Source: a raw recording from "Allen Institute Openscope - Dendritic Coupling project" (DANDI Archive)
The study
Awake head-fixed mice, free to run on a wheel, watch Gabor-patch sequences or natural movies whose learned patterns are later violated. The collection was made to ask whether coupling between apical dendrites and somata depends on how well visual input matches predictions.

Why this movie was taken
It is one recording of many, not chosen for what it shows. Male mouse 661749 (Cux2-CreERT2;Camk2a-tTA;Ai93, 120 days old), posteromedial visual area. Layer 2/3 pyramidal neurons express GCaMP6f (brighter when calcium rises). Two planes filmed together by two-photon: left, nominal 45 µm, aimed at apical dendrites (may include upper somata); right, nominal 157 µm, aimed at cell bodies. Bright cells can ghost at the same spot in the other panel. Contrast is fixed, set separately per panel. Motion-corrected and denoised by the authors; 9.5 Hz, 3 raw frames averaged per frame; 160 frames, 0 to 50.12 s, a short excerpt. Scale not recorded. Movies: 'Touch of Evil' reversed then forward 0.8-9.8 s; 'worms' reversed then forward 10.8-19.8 s; 'flower' forward 20.8-29.8 s; 'worms' reversed 30.8-39.8 s; 'flower' reversed then forward 40.8-49.8 s; 1 s blanks between. The mouse ran on and off: mostly still around 2.5-7.5 and 17.5-22.5 s and at the end, often 30-60 cm/s otherwise.

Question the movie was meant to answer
Does activity in either plane change with the movies, their reversals or running, and how do the two planes compare?

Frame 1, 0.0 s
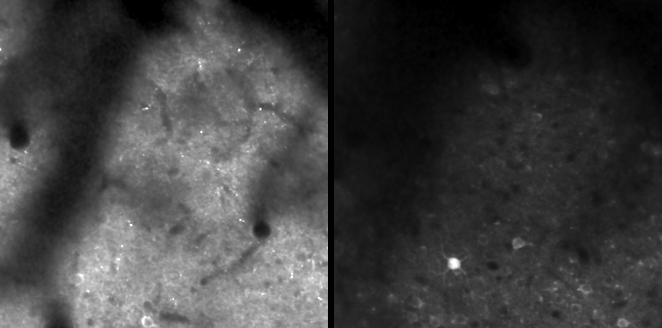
Layer 2/3 pyramidal neurons here receive input at two levels. Their apical tufts, near the pial surface, receive largely feedback and modulatory input, while basal and perisomatic dendrites collect more of the feedforward visual drive. Calcium rises at the soma mainly when spikes open voltage-gated channels. In the tuft it can come from local synaptic and dendritic events or from back-propagating spikes, and the experiment asks whether these compartments move together as familiar movies are reversed and the mouse runs.

In the shallow plane, GCaMP6f fills a dense felt of fine processes that cannot be traced to single cells. The bright puncta are probably dendrites cut in cross-section, spines or axonal boutons, and a few ring-shaped somata show that upper layer 2 cells are included. Blood vessels exclude the indicator, and the large surface vessels also shade the tissue beneath them, so the deep plane is dim there for optical reasons.

Deeper, somata appear as faint rings because GCaMP6f stays out of the nucleus. One cell is filled throughout, with its dendrites visible: it may be firing strongly, or may be overloaded with indicator. The first movie has not begun, so this is a pre-stimulus baseline. One frame cannot separate activity from expression level.

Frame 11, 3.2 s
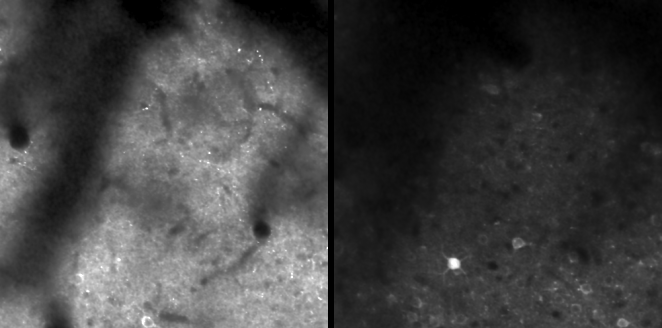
A single deep pyramidal neuron probably fired a short burst of spikes just after the reversed movie began. Its ring-shaped soma, beside the filled cell, roughly doubles its resting brightness, peaks at 1.3-1.6 s and has lost about two-thirds of the gain by 2.2 s, as expected when GCaMP6f releases calcium after a burst. One response near movie onset cannot establish visual drive, because the mouse was also slowing down.

In the shallow plane, one fine process becomes active: a curved string of puncta near the upper edge of the tissue rises from about 1.5 s and is strongest now, and a bright punctum at mid-field rises with it. Puncta lighting up in line suggest one beaded axon or spiny dendrite carrying a shared signal, though the parent cell is unknown. A separate row at mid-field was already lit before the film began and has hardly changed, so the film did not start it. No matching soma brightens in the deep plane at 2.5-3.2 s.

Most somata and the surrounding neuropil hold steady, so activity is sparse. The filled cell's dendrites also stay unchanged, which favours indicator overload over strong firing.

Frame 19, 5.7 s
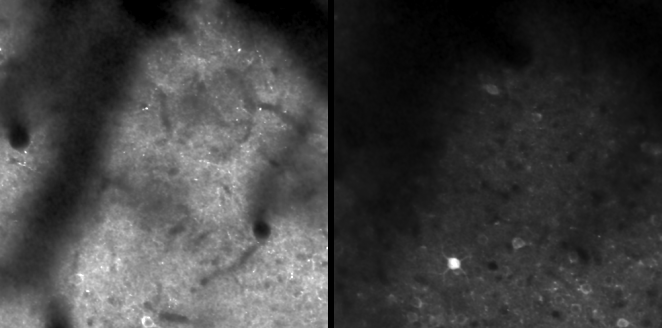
The shallow string that was active at 3.2 s is falling silent, probably because its spiking or synaptic input has stopped and calcium is being pumped out. It fades together, still strong at 3.5 s, weaker by 4.1 s and about half gone now. This shared decline strengthens the idea that its puncta belong to one axon or dendrite. The separate mid-field row dims more slowly and several of its puncta stay lit. Three isolated bright puncta hardly change, so they more likely reflect high indicator content or resting calcium than these brief events.

Across the large vessel, another thin process becomes clearer from about 4.1 s, and a single punctum at the far side of the field flashes near 5.0 s, so activity passes between separate elements rather than rising across the plane.

Deeper, a soma near the upper edge of the lit tissue steps up by about 15% at 5.0 s and then stays flat. A few spikes should give a rise and a decay, so this shelf may be signal that the denoising has blended in from neighbouring seconds, and it is not safe evidence of firing. The mouse is still throughout, so running onset cannot explain these changes, but one pass cannot tie them to the film.

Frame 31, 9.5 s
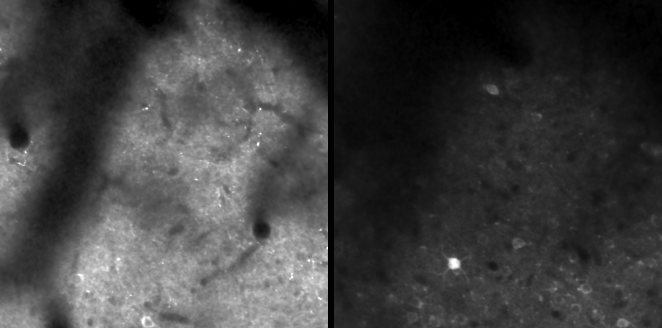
The deep pyramidal neuron near the upper edge of the lit tissue fires a strong burst, probably many spikes in quick succession. Its soma is only slightly raised at 7.6 s, reaches almost three times its resting brightness by 8.2 s, has lost half of that gain by 8.8 s and is only slightly raised now. This fast rise and decay fits spike-driven calcium entry followed by clearance and GCaMP6f unbinding. The flat step seen since 5.0 s runs straight into this burst, so it is better read as denoising drawing on frames about 3 s ahead than as earlier spikes. Neighbours and the filled cell stay steady, so the burst is not a shared arousal wave, although the mouse was starting to run again at about that time. Running could have raised this cell's excitability, or a scene could have driven it; one event cannot decide.

In the shallow plane, a punctum beside a small vessel flashes at 8.5 s and its neighbour at 9.5 s, with a few others scattered over the field near 8.5 s. They outline no tuft and could coincide with the burst by chance. The process across the large vessel peaks near 6.9 s and then dims, and the mid-field row keeps fading. This cell's own tuft cannot be identified, so nothing here tests coupling.

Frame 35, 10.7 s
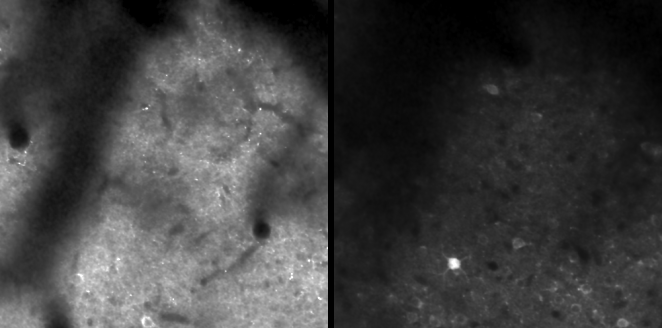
The most active elements are returning toward rest as the screen goes blank (9.8 s). The deep neuron that burst at 8.2 s shows no second rise; its faint remaining signal sits on a low shelf like the one before the burst, so it need not mean that calcium is still high.

In the shallow plane, the second punctum of the short line beside the small vessel stays bright through 9.8 s, then weakens steadily and is faint by 10.7 s, while the first has been fading since 8.5 s. The process across the large vessel also loses some of its continuous outline, leaving mainly its brighter puncta. The surrounding neuropil dims by about 1%, but this slide begins before the blank, near 9 s, so loss of the film did not start it. It also falls while the mouse runs faster, which is the wrong direction for simple arousal; a small focal shift during running could do the same.

A punctum lying over a small branch vessel brightens from about 10 s, so not everything falls silent. No new deep soma responds to the film's disappearance, and the filled cell's dendrites remain unchanged.

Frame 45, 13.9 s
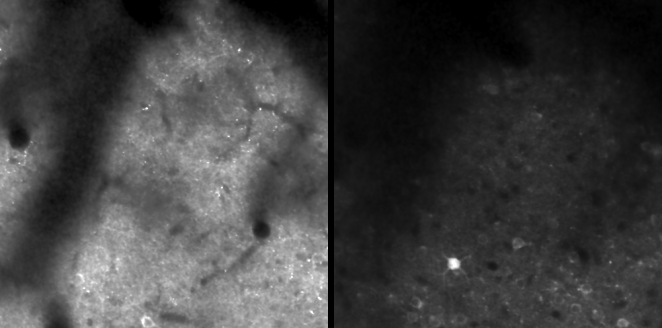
The upper deep neuron has been back at rest since about 12 s, with no second burst as reversed 'worms' begins (10.8 s). In other mice GCaMP6f loses half its signal within about 0.15-0.35 s of the last response peak (PMC4177405), so a tail of several seconds might suggest continued weak firing. Here, however, the low shelf lasts about 3 s after the burst and mirrors the flat step that came about 3 s before it. Spikes cannot act backwards in time, so both are probably traces of denoising and the cell most likely fired one brief burst.

In the shallow plane, activity keeps moving between small elements. The pair beside the small vessel dims, the punctum over the branch vessel peaks near 11 s and stays lit, and a small cluster beside a mid-field capillary strengthens. These are probably separate boutons or dendritic segments with different inputs.

The neuropil, lowest near 11.7 s, recovers to its level at the start of the blank by 13.9 s. The recovery comes about 2 s after the film starts, so a link to visual drive is weak. One ring-shaped soma near the lower edge brightens slightly at 13.9 s, perhaps from a few spikes; no other deep soma bursts.

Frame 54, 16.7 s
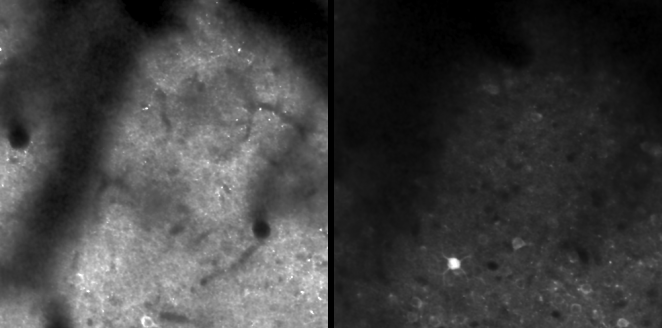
The deep pyramidal neurons stay quiet through this stretch of 'worms', including the middle of the clip, where playback probably switches from reversed to forward. No soma shows a clear burst, and the upper neuron that fired at 8.2 s remains at rest. If the reversal was detected here, it did not recruit a visible burst in these cells, though small firing could be missed: in recordings that paired imaging with electrodes, most events of one or two spikes went undetected (PMC8060029).

In the shallow plane, small elements come and go separately. The beaded process across the large vessel, beside a smaller penetrating vessel, peaks at 14.8 s and is weaker by 16.7 s, while another punctum in the same patch flashes about a second later, at 15.8 s. The cluster beside the mid-field capillary peaks near 15.4 s and then fades. Declines over seconds probably reflect dwindling spiking or synaptic input, although denoising smooths their time course. A slight focal shift could contribute, but other bright puncta persist. The fading begins before the mouse becomes mostly still, so stopping alone is a poor explanation.

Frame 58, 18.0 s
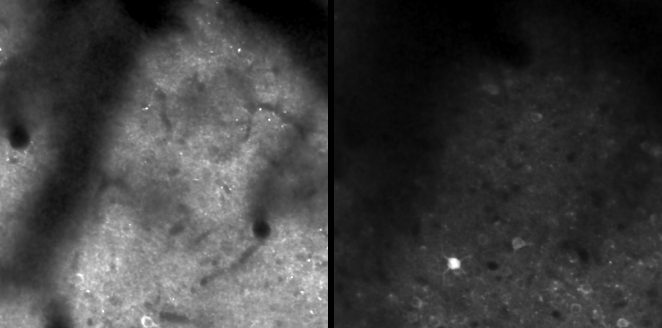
A scattered handful of elements fire in both planes as the mouse slows to a stop near the end of 'worms'. In the deep plane, a short, elongated structure near the lower edge, probably a dendrite or a soma only partly in focus, brightens sharply at 17.0-17.3 s, and part of the lower edge elsewhere brightens weakly at 17.7 s.

In the shallow plane, at least five separate puncta flash at 17.0-17.3 s, including one beside the mid-field capillary and one at the far side of the field, and most are dimmer by 18.0 s. The rest of the cluster beside the capillary keeps losing calcium, so neighbouring puncta behave independently. The flashes are too far apart to belong to one process, and their bunching is no greater than chance could give for events this frequent. They could also reflect a shared input as running slows.

The surrounding neuropil dims by about 1%, as might happen if lower arousal reduced many small inputs at once, but a slight change in focal depth would look the same. The filled cell stays unchanged. Stopping neither silences nor recruits the deep somata as a group.

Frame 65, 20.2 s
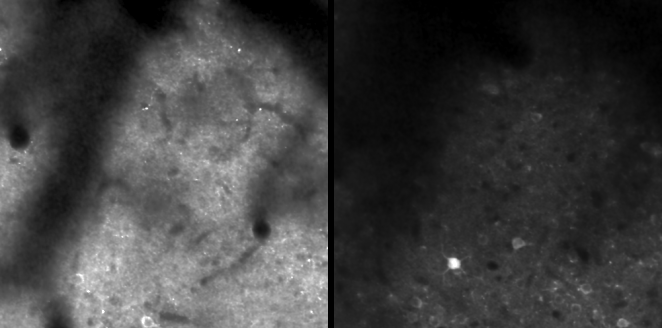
Activity is sparse but not absent as the mouse stands still and 'worms' ends at 19.8 s. Two small deep structures some distance apart brighten together at 18.6 s, each by roughly a fifth to a quarter, and fade within a second. They are irregular rather than clean rings, so they are probably dendrites or cells only partly in the plane. Their shared timing could be a common input or coincidence, and it follows the stop rather than a change in the film.

In the shallow plane, neighbouring elements move in opposite directions. The puncta beside the mid-field capillary dim from about 18.6 s, and those next to the penetrating vessel across the large vessel are faint by 20.2 s, while the short process nearer the centre brightens to a peak near 20 s. A general focal shift would not do this, so they probably lose or gain their own spiking or synaptic input. Both trends begin before the blank, so the film's end did not start them.

The neuropil stays about 1% dim, which fits reduced arousal-linked input, but a slight change in depth remains possible. No deep soma shows a clear burst at the film's end, as at the earlier blank, although this one has lasted only about 0.4 s so far.

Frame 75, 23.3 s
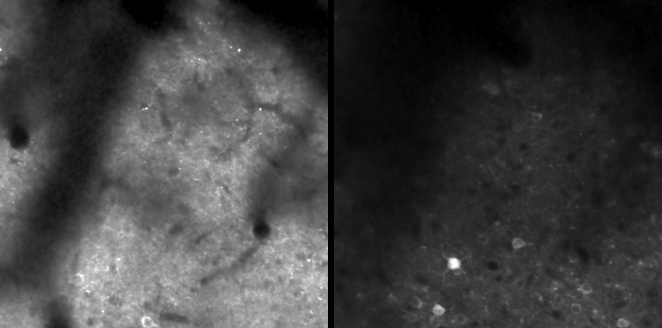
Three deep pyramidal neurons fire together around the start of forward 'flower' (20.8 s). The one beside the filled cell fires most strongly: its soma is already bright at 20.8 s, peaks near 21.1 s and has lost most of the gain by 21.8 s. Two ring-shaped somata near the lower edge brighten more modestly, one at 20.8 s and the other at 21.1 s. This is the first time several somata have burst at once, as a shared visual input at film onset could produce. The strong cell also responded near the first film's onset, but none of the three visibly responded when 'worms' began. The mouse is now still, so slowing down is not required. Averaging blurs the start, so the rise could belong to film onset or the end of the blank.

Later, a neighbour of the two lower somata fires strongly between 22.7 and 23.3 s, as the mouse is probably leaving its still period. Film content could equally have driven it, and most other somata stay steady.

The shallow plane shows no broad matching flash: a single punctum across the large vessel lights at 20.8 s, while the short central process fades and the isolated bright puncta persist.

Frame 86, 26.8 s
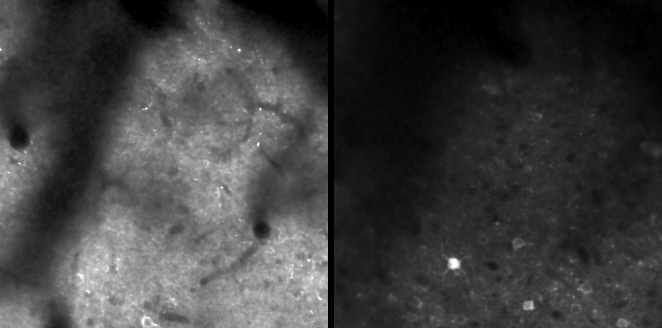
Different deep pyramidal neurons take turns firing as 'flower' continues, with no sign of the population rising together. The lower-edge neuron that was bright at 23.3 s has lost about two-thirds of its gain by 24.0 s, much as the upper neuron did after its 8.2 s burst, which fits one brief burst followed by prompt calcium clearance in both. A tiny bright point in the upper part of the deep plane flashes at 26.2 s; it is too small for a soma and is probably a dendrite. Another soma, barely visible at 26.2 s, is strongly lit by 26.8 s, probably from a new burst that a scene in the film or running could have driven. Most other somata and the filled cell hold steady.

In the shallow plane, the short central process flashes at 25.5 s, a punctum beside a small vessel on the far side of the tissue from the large vessel lights up by 25.9-26.2 s and stays bright, and puncta in the central field strengthen over seconds. They may be separate boutons or dendritic segments, and the punctum rises before the soma, so that burst probably did not cause it. The neuropil gains only about half a percent although the mouse has resumed running, which weakens arousal as the reason it dimmed earlier.

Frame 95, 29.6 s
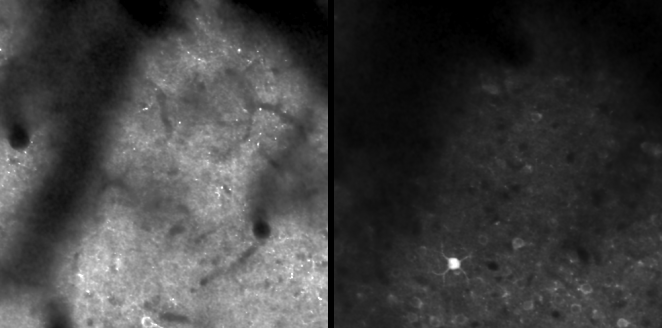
The deep neuron that had just burst at 26.8 s clears its calcium quickly, having lost most of its signal by 27.7 s, so it probably fired one brief burst. A ring-shaped soma far across the lower field brightens weakly at about 27.4 s, soon after it, and an irregular structure near the lower edge fires more clearly at 29.0-29.3 s as 'flower' nears its end. The deep cells are therefore still taking turns.

The filled cell's dendrites stand out farther from its soma from about 28.1 s and remain at the same level at 29.6 s. A burst should rise and decay, so this abrupt but flat step is more like the shelf that denoising left around the upper neuron's burst than like firing. A slight depth shift is another possibility.

In the shallow plane, a punctum next to a small central vessel lights up by 28.1-28.4 s and persists, while the one that appeared by 26.2 s dims only a little. The curved string near the upper edge also regains some calcium, strongest near 28.7 s, together with a bright punctum at mid-field; the mid-field row does not follow. These elements probably receive or carry separate signals, again with little shared change in neuropil.

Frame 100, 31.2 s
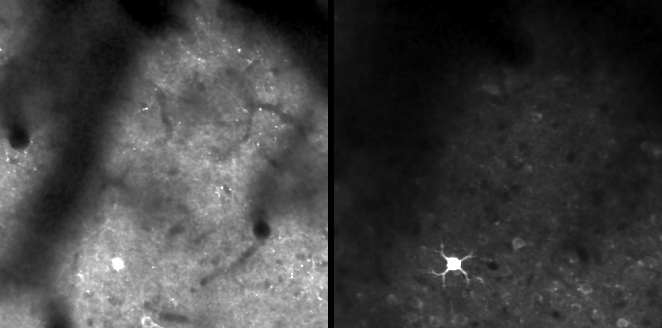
The filled deep neuron now loads heavily with calcium, probably from a strong burst of spikes. Its soma and basal dendrites change little through 30.6 s, brighten together by 30.9 s and are brighter still at 31.2 s, as back-propagating spikes could produce, although averaging hides which compartment rose first. Its neighbours barely change, so a focal shift is unlikely. The flat step in its dendrites since about 28.1 s leads straight into this burst, so it was probably denoising rather than earlier firing. The cell is clearly not silent, although its indicator-filled nucleus still suggests overload, which can distort calcium handling. Just before, during the blank, a separate soma in the middle of the deep plane flashes briefly at 30.0 s.

The filled cell's rise falls close to the start of reversed 'worms' (30.8 s). It showed no such response to the same clip at 10.8 s, so the film's onset alone does not explain it.

The round spot that appears with it in the shallow plane lies at the matching position and is most likely optical ghosting, not apical activity. The rest of that plane shows no shared rise, so this looks like one cell's event.

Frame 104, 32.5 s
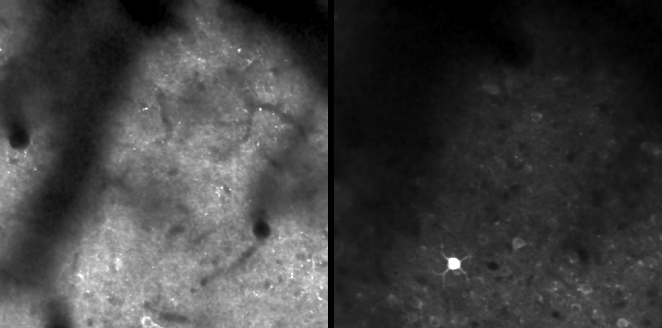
The filled deep neuron has stopped firing strongly and is clearing its calcium load. Its basal dendrites lose over two-thirds of their gain between 31.2 and 31.8 s, then level off to 32.5 s, with only their thicker stems near the soma standing out. Pumps and indicator unbinding would produce the steep decline. The level that follows is about as high as the flat step that preceded the burst, so much of it may be denoising and it does not by itself show a second, slower phase of clearance. The burst was brief.

The core of the soma is too bright to read, but its edge falls with the dendrites, and its counterpart in the shallow plane fades in step, from a strong spot at 31.2 s to a faint patch by 31.8 s. This strengthens the ghosting explanation, and makes the spot a rough readout of somatic calcium rather than of its tuft.

Neighbouring somata show no clear burst as reversed 'worms' continues. In the shallow plane, puncta beside the penetrating vessel across the large vessel weaken, while the isolated bright ones persist, so the event did not spread visibly.

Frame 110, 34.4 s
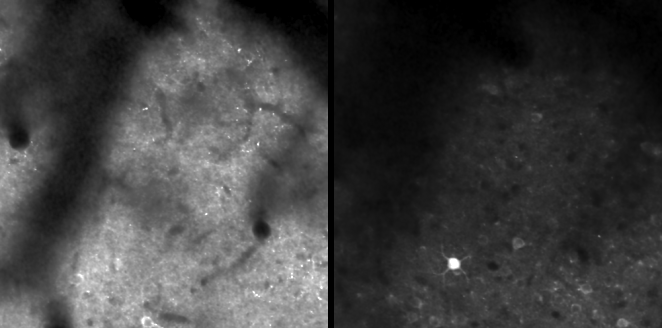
The filled deep neuron keeps clearing calcium, with no second burst as reversed 'worms' plays on. Its basal dendrites hold a low level until about 34.1 s and then drop at 34.4 s, some 3 s after the peak. That abrupt end mirrors the abrupt step before the burst, so it is probably the edge of the denoising window rather than the moment clearance finished. The soma gives better evidence: its core is clipped at the peak but dims steadily between 32.5 and 34.4 s, and the faint patch at its matching position in the shallow plane weakens too. Somatic calcium is probably still falling because a large load, or excess indicator that buffers calcium, slows the return to rest.

In the shallow plane, the puncta beside the small central vessel lose calcium over the same period. They sit well away from the filled cell and nothing here links them to it, so they probably carry a separate input that is winding down. The punctum beside the small far vessel that lit at 26.2 s brightens again from about 34.1 s, which argues against a shared change in focus.

No deep soma bursts clearly, so this stretch of the film recruits no visible group of cells.

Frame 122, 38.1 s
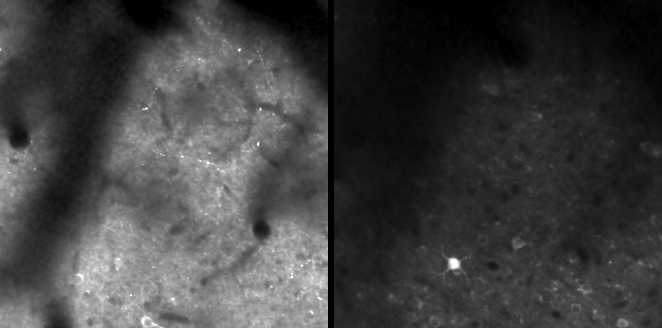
Two fine shallow fibres become active in turn while reversed 'worms' plays on. The curved string near the upper edge flashes at 35.9 s, with its puncta rising together alongside a bright punctum at mid-field, and has dimmed by about 37 s. The beaded mid-field row then loads with calcium, rising steeply from about 37.5 s and bright and long by 38.1 s. The faint glow of a few of its puncta from 35.6 s is a flat step some 3 s ahead of the bright phase, so it may be denoising, and the true build-up is probably faster than it looks. Spikes would cross the row in milliseconds, so its apparent lengthening is probably weaker boutons or dendritic segments becoming visible.

The same two elements were lit at 3.2 s during a different film, first as the mouse was stopping and now with it probably running, so neither one film nor one running state explains them.

A tight cluster of puncta nearer the lower edge loses calcium after about 35 s, while other bright puncta persist, arguing against a general focal shift. The filled soma reaches its pre-burst level only near 37 s, about 6 s after its peak, longer than denoising should add, so its clearance is probably slow. No other deep soma bursts clearly.

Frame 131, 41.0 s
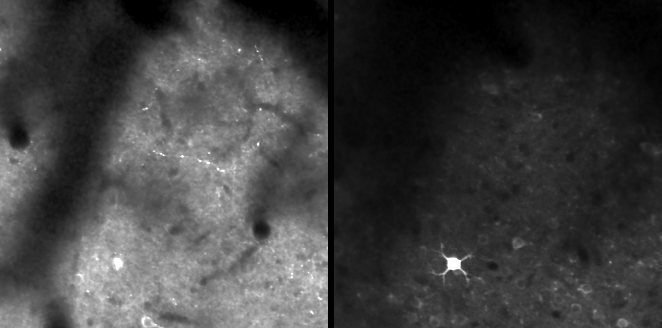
The filled deep neuron fires a second strong burst, its soma and basal dendrites nearly steady through 40.3 s and brightly loaded together by 41.0 s, probably as back-propagating spikes carry calcium entry into the dendrites. Like its burst at about 30.9 s, this falls close to a film's start (reversed 'flower', 40.8 s). The repeat makes an onset response more plausible, but the cell stayed silent at earlier onsets, so running, recent history or chance could still matter. Its neighbours do not join, and the matching spot in the shallow plane again fits ghosting.

The beaded mid-field fibre reaches its full calcium level by about 38.5-39.1 s and stays lit through the blank, so its activity does not need the film. The curved string near the upper edge is low at about 38.8 s and brightens again by 40.3-41.0 s. The two were lit together at 3.2 s, but the string also flashed at 28.7 and 35.9 s without the row, and their step-by-step changes are unrelated. They are therefore more likely separate fibres than branches of one cell. Both rise before the deep burst, so that burst did not start them.

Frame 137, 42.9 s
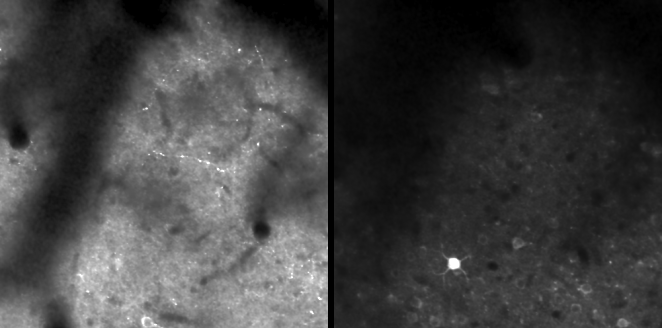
The filled deep neuron is clearing calcium after its second burst, probably because firing stopped soon after 41.3 s and pumps then caught up. Its basal dendrites stay brightly loaded at 41.0 and 41.3 s, lose most of their gain by 41.6 s and then level off, leaving mainly the stems near the soma by 42.9 s. The first burst decayed in much the same way. The flat low level after each steep fall is probably denoising, so what the two events share is rapid dendritic clearance; their later course cannot be compared. The soma dims more slowly, as it did before, and the ghost spot in the shallow plane collapses in step with the dendrites. No neighbouring soma bursts as reversed 'flower' continues.

In the shallow plane, the mid-field fibre stays lit throughout and the curved string persists too, perhaps slightly weaker. Calcium held for over four seconds in the fibre, far beyond GCaMP6f's sub-second decay in other mice (PMC4177405) and longer than denoising should stretch a brief event, probably needs repeated spiking or sustained input. Neither follows the deep cell's rise and fall, which argues against either belonging to its apical tuft, though weak back-propagation could hide a link.

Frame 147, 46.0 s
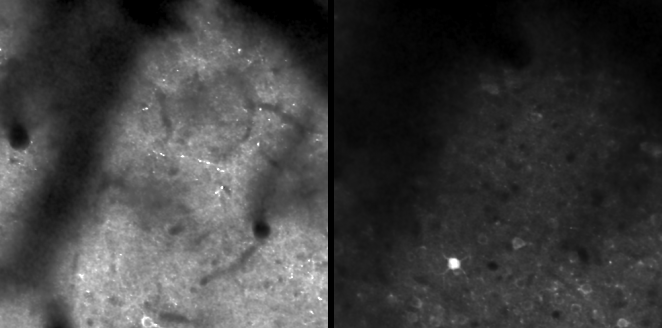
A deep neuron near the lower edge fires again at 44.1-44.5 s, brightening by about 30% and falling back by 44.8 s. It is the cell that burst at 26.8 s, and a ring-shaped soma far across the lower field brightens weakly with it, as it did then. Both pairs of events fell during 'flower', first played forward and now reversed, which hints that a scene in this film drives them; two occasions are few. The burst comes about a second before playback probably turns forward near 45.3 s, and no soma bursts at the switch itself, so a reversal response, if present, is too sparse or weak to see.

The two shallow elements now part company. The curved string near the upper edge fades after about 44 s and is nearly gone by 46.0 s, apart from a brief late brightening at its lower end, while the beaded mid-field fibre stays lit. This fits two separate fibres. The puncta beside the small central vessel instead gain calcium, building from about 42-43 s and bright by 46.0 s, too early for the switch to have started them.

The filled cell's dendrites return to their resting level by about 44.8 s, and its soma follows more slowly.

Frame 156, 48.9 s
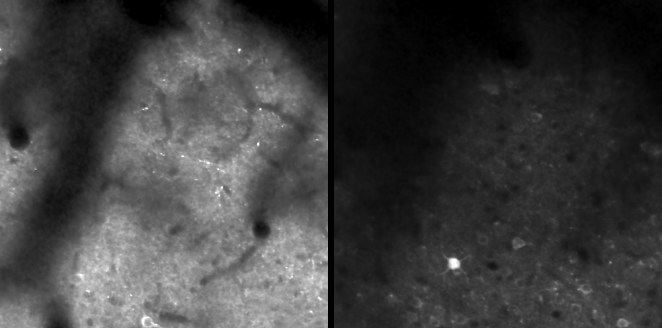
Two deep neurons near the lower edge fire together at 46.7-47.0 s, as forward 'flower' plays. The brighter is the cell that burst at 23.3 s, also during forward 'flower'; a soma nearby joins it more weakly, and both are nearly back to their neighbours' level by 47.3-47.6 s. A second burst by the same cell in the same film supports scene preference a little, but it has fired only twice, and the mouse was probably moving on both occasions.

In the shallow plane, the mid-field fibre is gradually losing calcium, probably because its repeated firing or input is winding down. It is still bright at 46.0-46.7 s, weakens from about 47.3 s and is clearly dimmer by 48.9 s. The puncta at its end nearer the large vessel fade most, while the central ones remain visible, probably because weaker segments drop below visibility first. The puncta beside the small central vessel are strongest around 46.7 s, then dim. A few scattered puncta flash at 46.7 s, close to the deep burst, but they lie far apart and nothing identifies them as its dendrites.

Several isolated bright puncta persist, so a focal shift alone is unlikely. The mouse is probably slowing or still by now, and falling arousal could reduce both inputs, but the fibre was also lit around the first stop.

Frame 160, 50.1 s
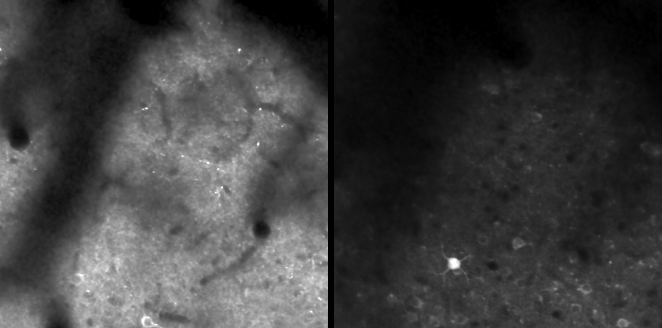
The filled deep neuron's dendrites become slightly clearer from about 49.2-49.5 s and hold that level to 50.1 s, but this is not good evidence of firing. The step is small and flat, with no burst-like peak, and it matches the shelves that preceded this cell's bursts at 30.9 and 41.0 s by about 3 s. Denoising could be importing a burst that falls just after the excerpt ends. The ghost patch shows the same small step, and neighbouring somata hold steady, so a depth change is less likely. Neither the film's end (49.8 s) nor the stop can be tied to it.

In the shallow plane, the mid-field fibre and the puncta beside the small central vessel keep losing calcium gradually, through the film's end, and no new element responds to the blank.

Across this excerpt, both planes show sparse, largely separate activity. Reversal and running have no consistent effect. Deep bursts fell near four of five film onsets, and three lower-field cells fired only during 'flower', so visual drive is plausible but rests on few events. Since no tuft can be matched to its soma, coupling remains untested.

